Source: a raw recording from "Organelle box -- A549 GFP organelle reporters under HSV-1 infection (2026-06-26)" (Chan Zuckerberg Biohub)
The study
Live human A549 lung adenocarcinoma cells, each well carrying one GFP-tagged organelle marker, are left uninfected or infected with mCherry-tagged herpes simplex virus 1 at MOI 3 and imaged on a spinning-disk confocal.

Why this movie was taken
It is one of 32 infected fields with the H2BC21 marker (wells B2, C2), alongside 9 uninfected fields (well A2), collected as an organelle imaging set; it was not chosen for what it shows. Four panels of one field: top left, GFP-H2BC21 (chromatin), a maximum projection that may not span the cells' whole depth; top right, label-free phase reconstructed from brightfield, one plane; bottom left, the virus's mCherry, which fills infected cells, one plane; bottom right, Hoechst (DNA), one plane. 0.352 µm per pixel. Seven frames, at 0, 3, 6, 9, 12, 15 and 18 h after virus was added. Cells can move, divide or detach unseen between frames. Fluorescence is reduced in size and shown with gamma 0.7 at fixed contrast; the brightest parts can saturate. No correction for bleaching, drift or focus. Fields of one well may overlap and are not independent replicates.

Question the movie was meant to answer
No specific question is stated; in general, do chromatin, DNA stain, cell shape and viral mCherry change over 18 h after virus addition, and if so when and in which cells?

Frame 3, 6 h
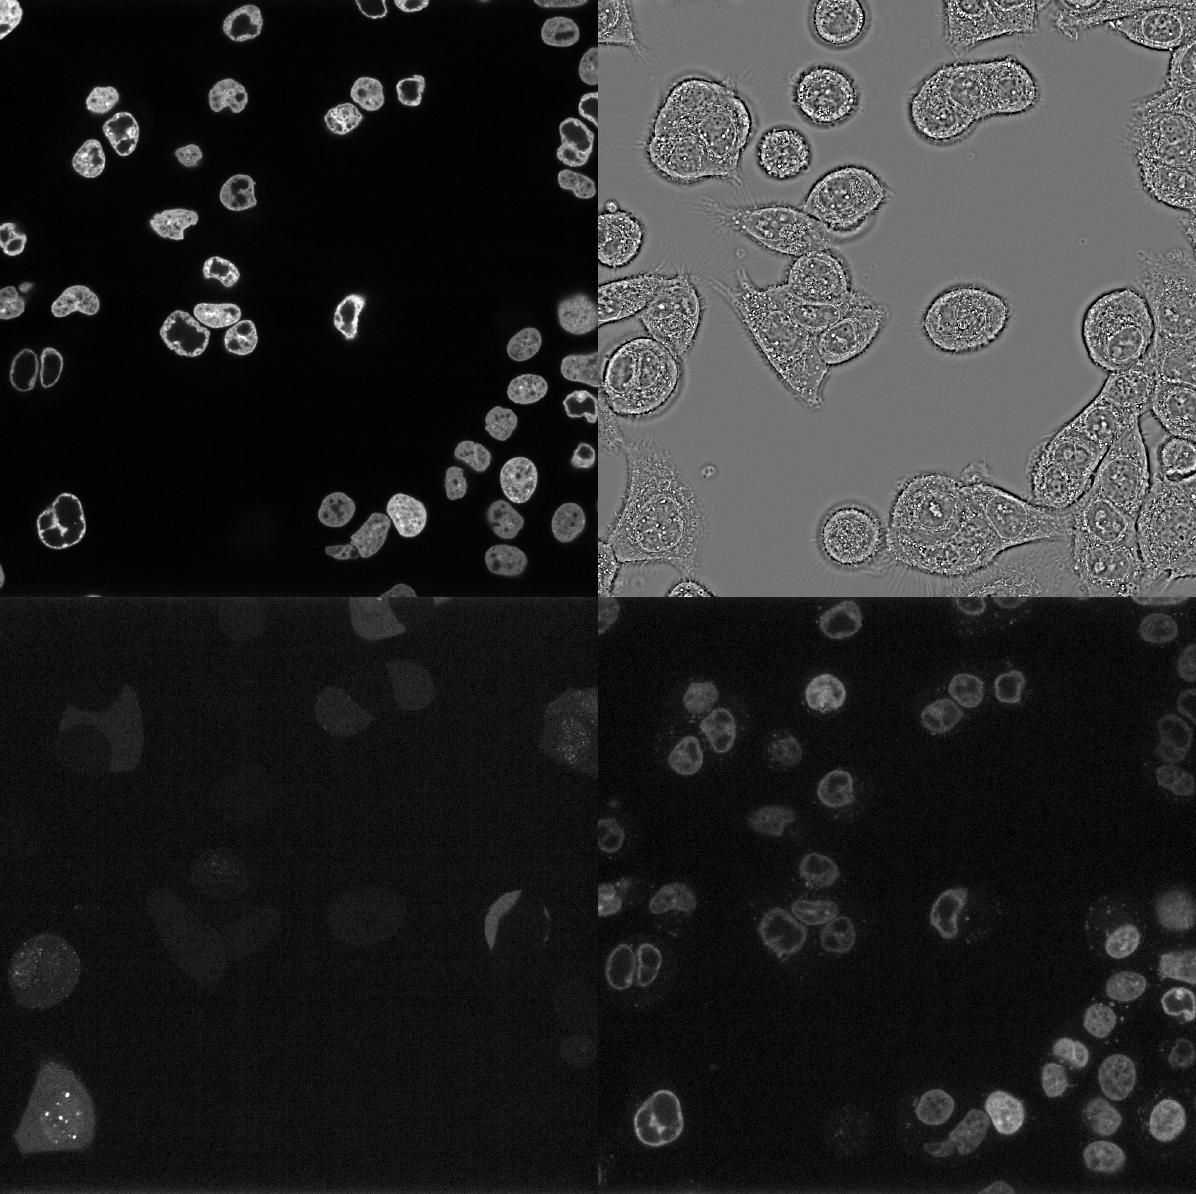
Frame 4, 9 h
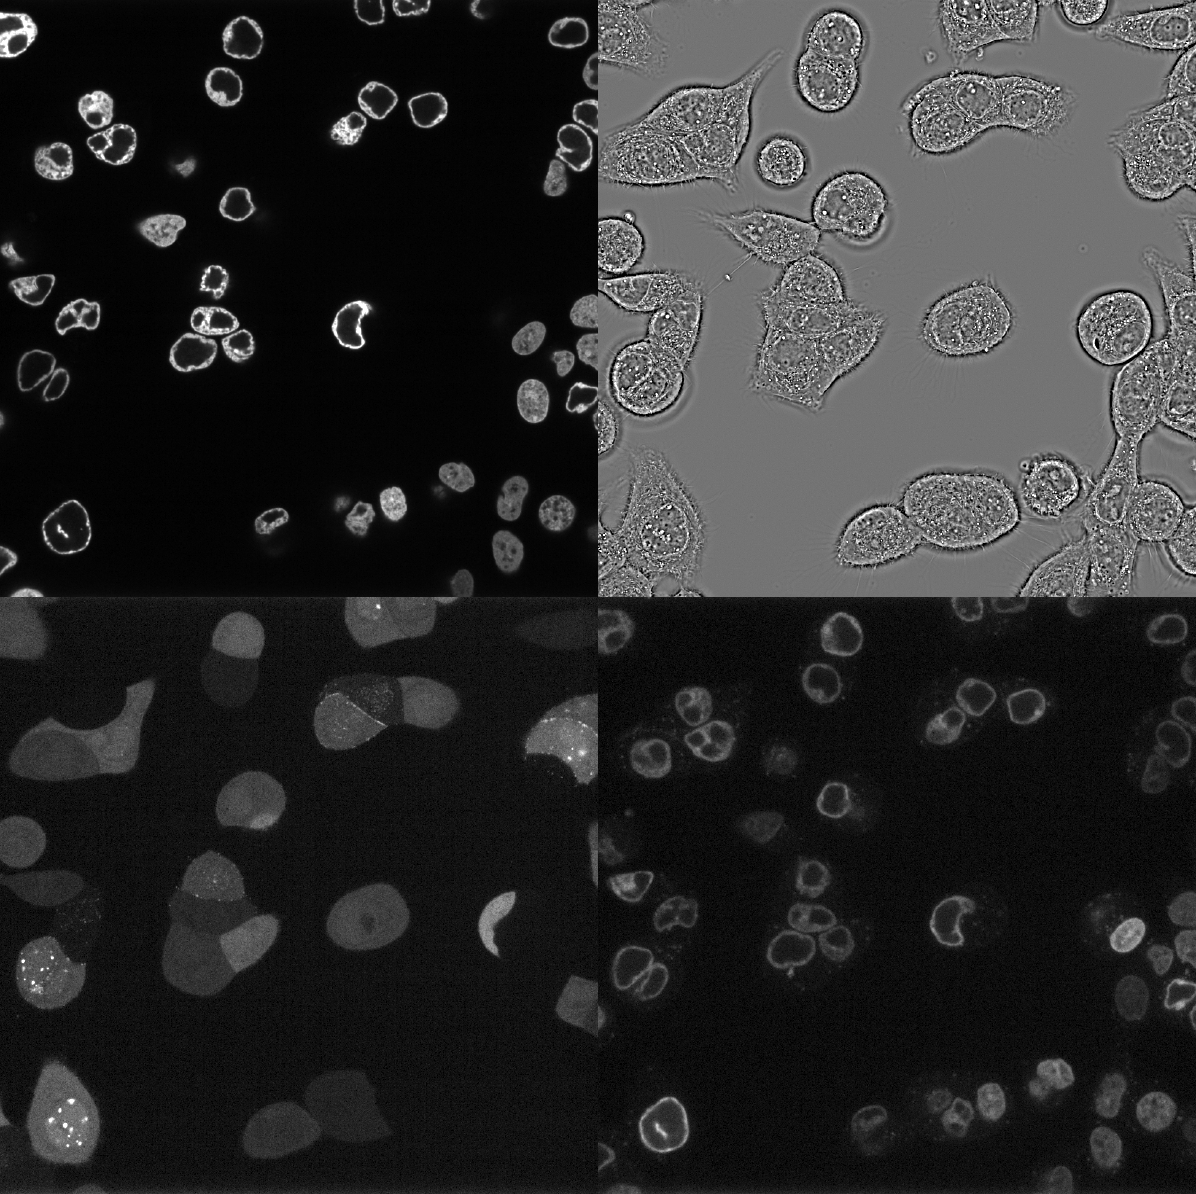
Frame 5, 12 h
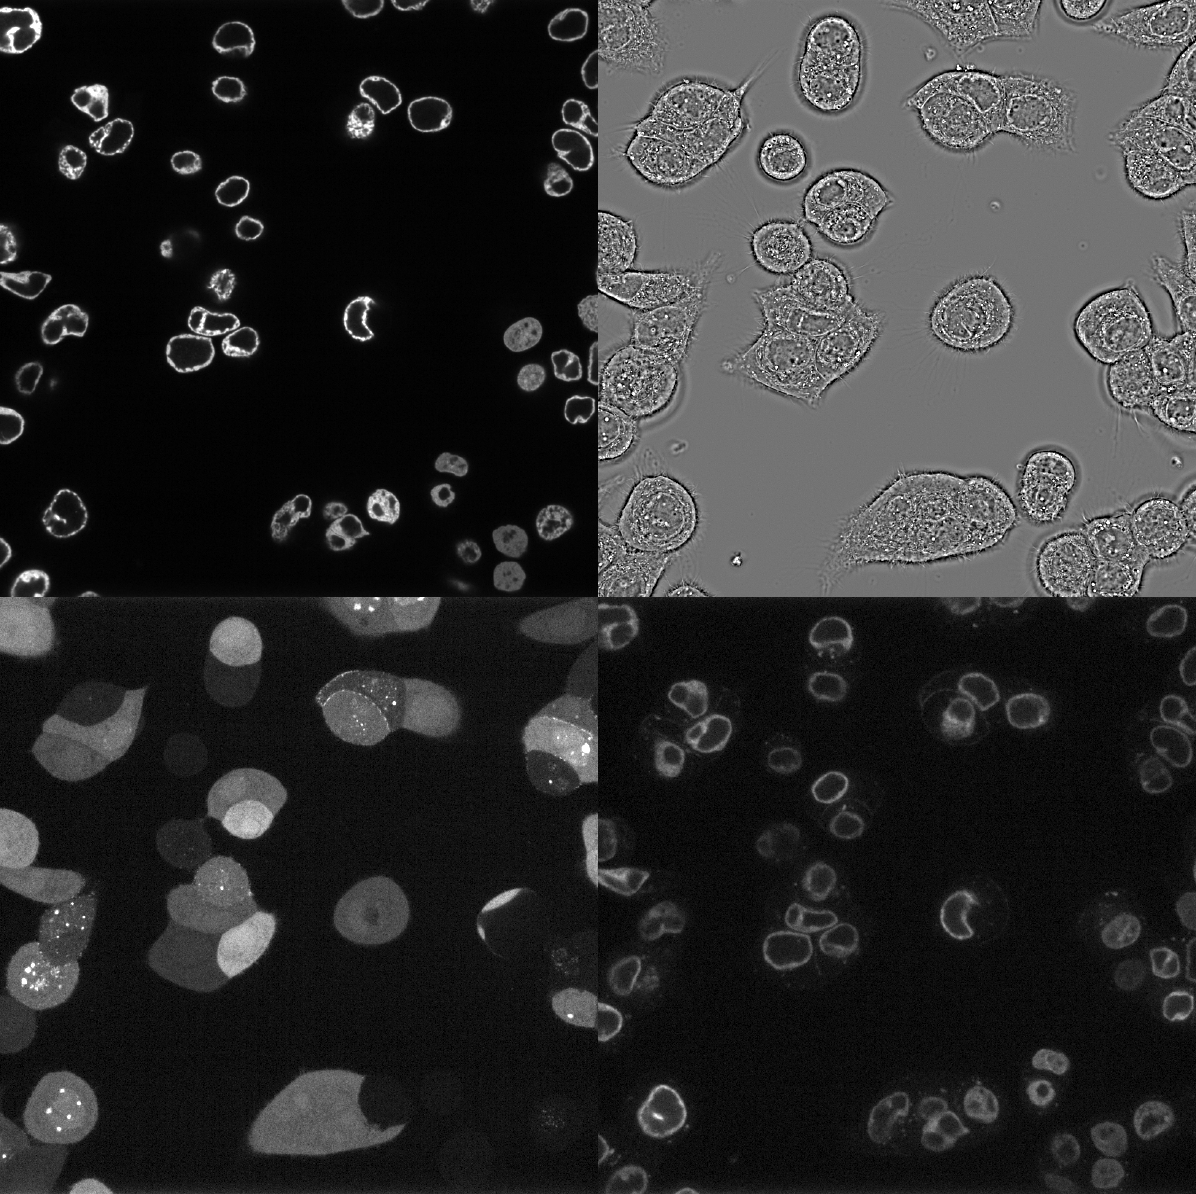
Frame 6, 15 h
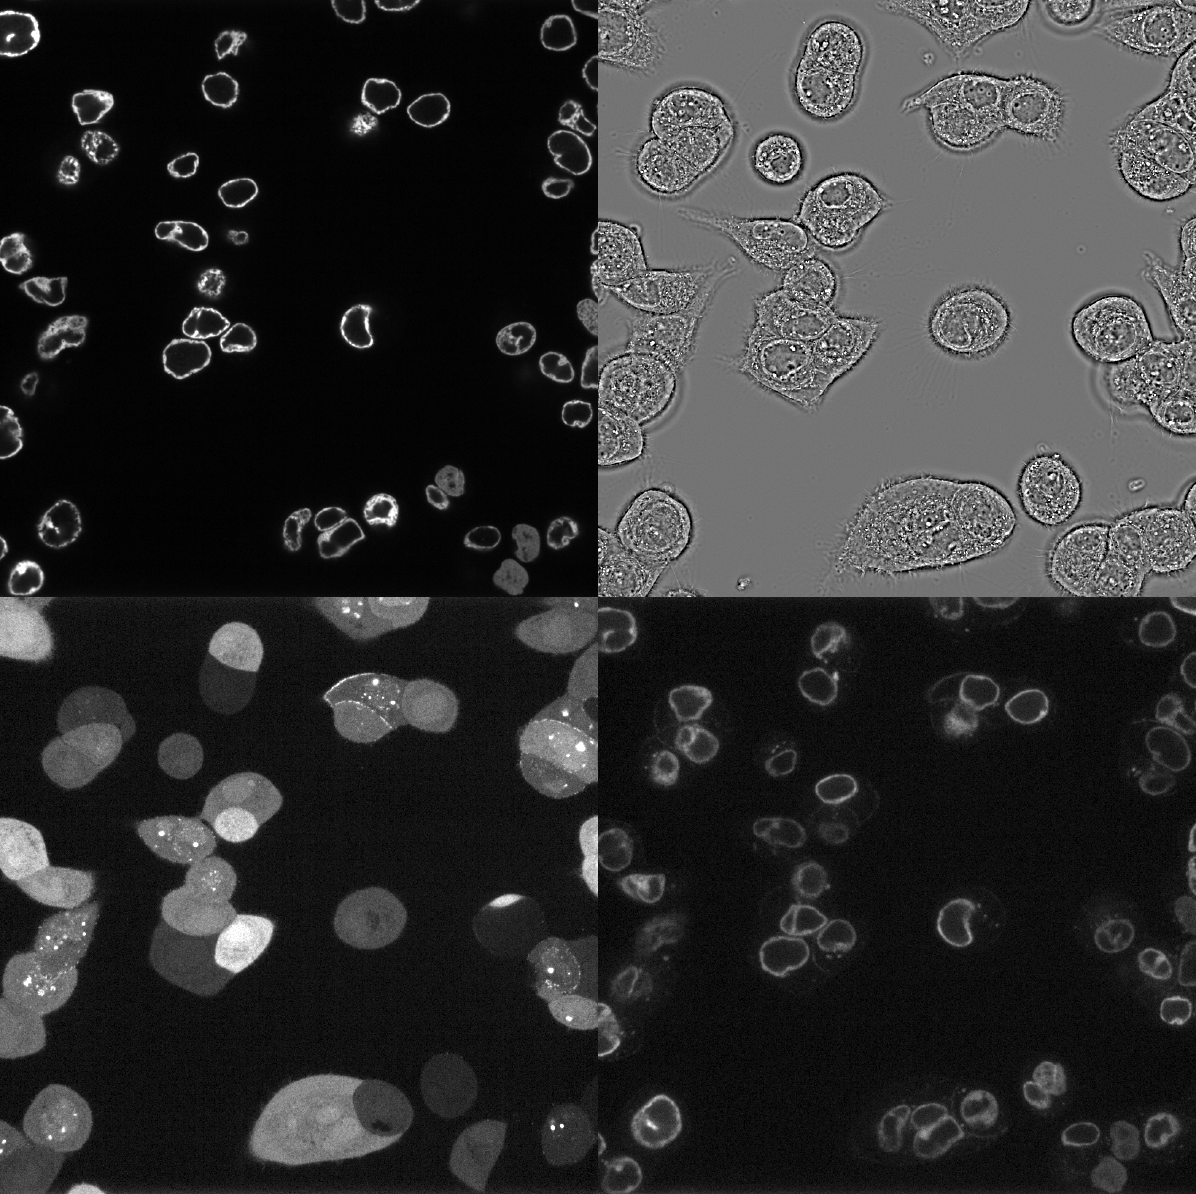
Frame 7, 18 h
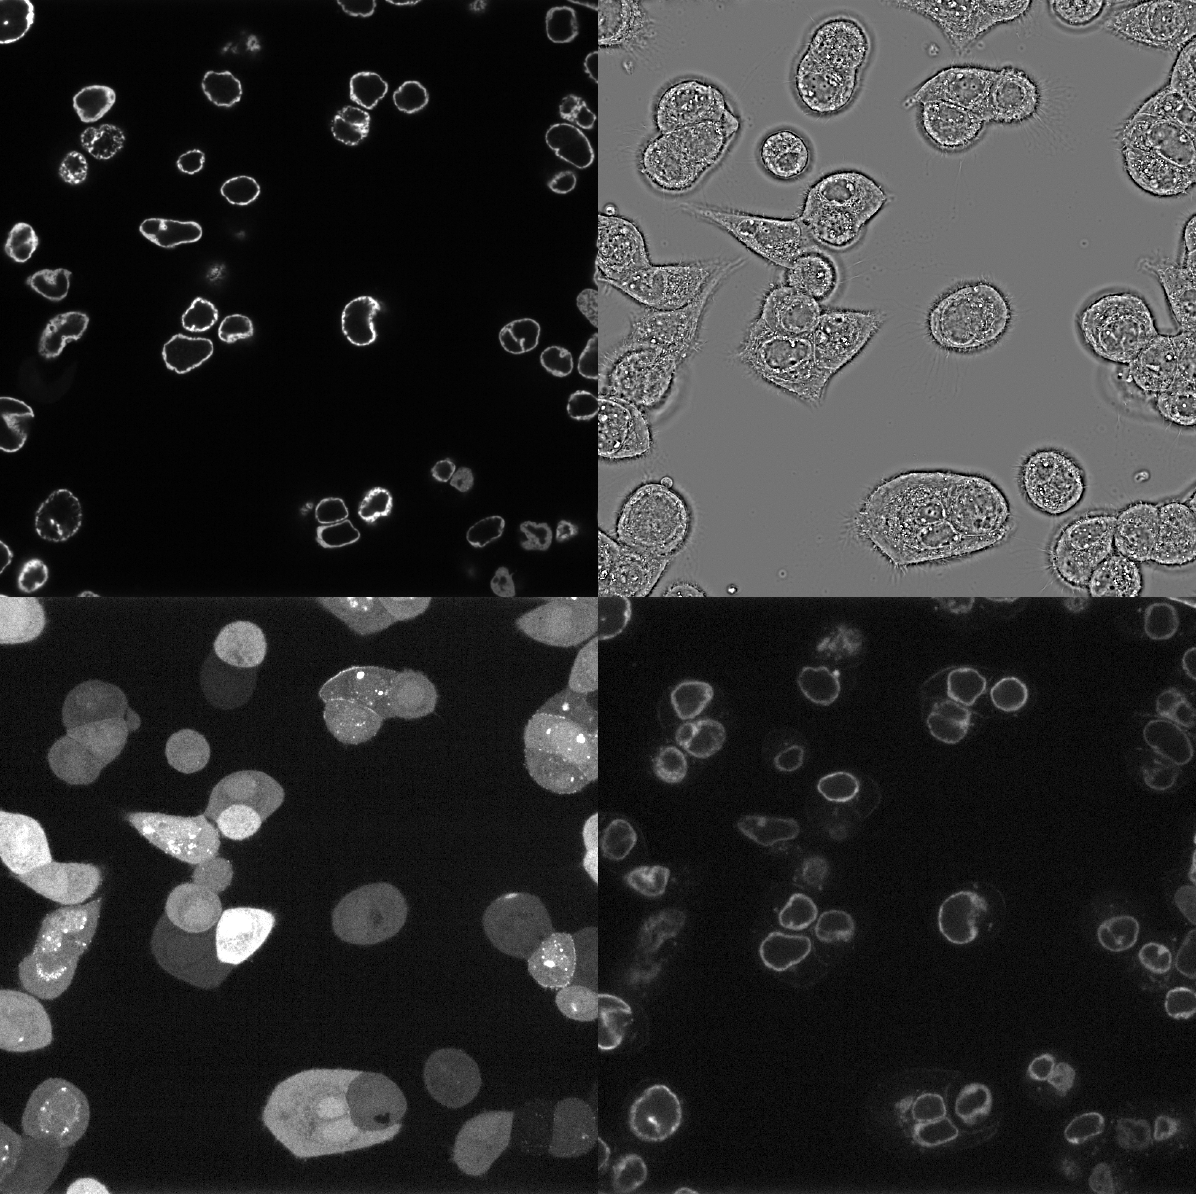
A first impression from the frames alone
Some infected cells hold a low mCherry plateau despite hollow nuclei; order of onset does not predict final brightness. Seen: several cells positive by 6-9 h with advanced chromatin displacement stay dim through 18 h, while a neighbour touching one of them climbs to display saturation. The early lower-left cell is overtaken by later ones. Inference: low reporter in a hollow-nucleus cell is not only a lag; cells may settle at different output levels, through host shutoff, genome number, cell volume or defective genomes. This complicates using mCherry as a clock or as a measure of infection stage.

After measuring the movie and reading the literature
Some fully herpes-remodelled cells stay dim for hours
Of 34 herpes-infected cells whose nuclei had been hollowed out for hours, 6 stopped gaining much of the virus's red reporter at a low level, in the clearest pair about eight times dimmer than a touching infected neighbour, so the reporter's brightness alone does not tell how far an infection has gone.

Two limits first. The test that would settle this, integrated 3D mCherry, cannot be run on one-plane data, and nothing here measures viral genomes or late proteins, so cause is untested. And the title's onset clause is too broad: over all 82 positive tracks later starters end dimmer (rho -0.34).

What is seen: an infected cell pushes its chromatin to the nuclear rim and fills with viral mCherry, and the two do not scale together. With the display gamma undone, the hollow-nucleus lower cell of the top pair goes 2.7, 5.0, 5.3, 5.6% of full scale from 9 to 18 h while its touching partner reaches 43-47%. The broad island cell levels at 10-13% beside a neighbour that climbs to clipping; the isolated cell levels at 16-19%; the early lower-left cell is flat near 31% and is overtaken. One uninfected field has no hollow nuclei and no mCherry.

Across four infected fields, 34 cells were positive by 9 h and hollow from 9 to 15 h. Their 18 h levels span 5-98%. Seventeen gained under a quarter from 12 to 18 h; six of these sit below 20% (three to eight with other cut-offs). Pictures confirm the six. The other 17 were still rising. Strict cases occur in two of three other infected movies; field_B_2_13 has none.

Could the data form have made this? Resizing, gamma and clipping could not make a dim cell beside a bright one in one exposure. GFP is a projection, but the hollow nuclei are also clear in one-plane Hoechst. The one-plane mCherry could mislead, so I tested it: dim cells have Hoechst rims at least as strong as the rest (21.9 v 18.6). Area does not cancel the gap, and nuclear area is unrelated to level (rho 0.06). Volume is unmeasured.

Among cells positive at 9 h, the 9 h level ranks the 18 h level weakly (rho 0.24, p 0.10, n=48), the 12 h level well (0.70). One field disagrees (0.61). Onset in the 6 or 9 h bin shows no link (rho -0.05, CI -0.34 to 0.22), with 3 h sampling. Gains shrink with time since onset.

My inference is a burst of accumulation that ends at a cell-specific level. Metabolic arrest, silencing, shutoff and defective genomes remain open. The nearest paper opened, PMC5161387, reports stable single-cell HSV-1 mCherry levels tied to genome number. Left as new: low plateaus with completed chromatin displacement, in 6 of 34 cells. Practical point: mCherry brightness alone is a poor infection clock in these four fields, which may overlap.

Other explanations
1. Imaging plane (about 0.08 as main cause). Tested: if dim cells lay off plane, their one-plane Hoechst rim should be weaker. It is not: median rim 21.9 in cells below 20 against 18.6 in the rest; rho of mCherry with rim -0.34 (p 0.05, n=33). Nuclear and cytoplasmic mCherry agree in the top-pair cell (5.3, 5.6). Not excluded: Hoechst and mCherry planes may differ.
2. Dilution by volume (about 0.1). For: the broad cell has about 1.4 times its neighbour's area, and several low cells have large nuclei. Against: in-plane sums still differ about 7-fold and more than 5-fold; nuclear area shows no link to level (rho 0.06). True volume unmeasured.
3. Lag only. Excluded for the six plateau cells on the data at hand; it does explain the 15-18 h starters and may explain the three low cells still rising.
4. Gamma, black point, clipping, resizing (under 0.05): gamma undone; clipping only shrinks the contrast.
5. Bleaching against synthesis (about 0.05): neighbours under the same exposure keep rising.
6. Metabolic arrest or early death (about 0.15 for some of the six): outlines and rings persist and mCherry does not fall, but a cell that has stopped making protein looks the same.
7. Reporter-specific silencing, defective genomes, host shutoff: not testable here.

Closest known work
Nearest, opened: PMC5161387. HSV-1 with CMV-promoter mCherry, Vero cells filmed 16-18 h: relative brightness is largely kept from 4 to 16 hpi at MOI 100, less clearly at MOI 10, and correlates with number of replicating genomes (r 0.57 and 0.50). Same: stable per-cell levels. Differs: no chromatin readout in the passages read; other cell line and MOI. What is left as new: low reporter plateaus in A549 cells whose chromatin is fully displaced, 6 of 34, and rank that is weak at 9 h and firm at 12 h.
PMC6570482 (passages opened): variable onset, rate and level; abortive cells stop before replication compartments, unlike the hollow dim cells here.
PMC10901367 (passages opened): early-reporter onset poorly predicts late-reporter onset (R2 about 0.22); timing, not final level.
PMC12153267 (passages opened): late-protein reporter level varies; progeny only above a threshold.
PMC10374626 (passages opened): HSV-1 expression does not scale with cell size.
PMC7948757 (passages opened): stages vary between cells at each time.
PMC5676043 (passages opened): CFP onset depends on cell state.
PMC6832731, PMC5378911 (abstracts only): chromatin marginalisation.

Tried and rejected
- Clipping or gamma as cause: linearised values still differ.
- Dim cells uninfected: excluded by hollow nuclei and mCherry above background.
- Dim cells off plane: Hoechst rim not weaker.
- Automatic track of the bright neighbour was wrong at 9-12 h (merged nucleus); hand track used.
- One statistics run failed on an index, redone.
- 'Onset never predicts brightness': rejected (rho -0.34 over all onsets).
- Two classes, dim and bright: not supported; levels form a spread.
- My earlier wording 'five to eighteen times dimmer than a touching neighbour' was wrong: the eighteen-fold pair do not touch. Touching pairs measured here: about 8-fold (top pair), at least 8-fold (island, clipped), about 5-fold (field_B_2_4).

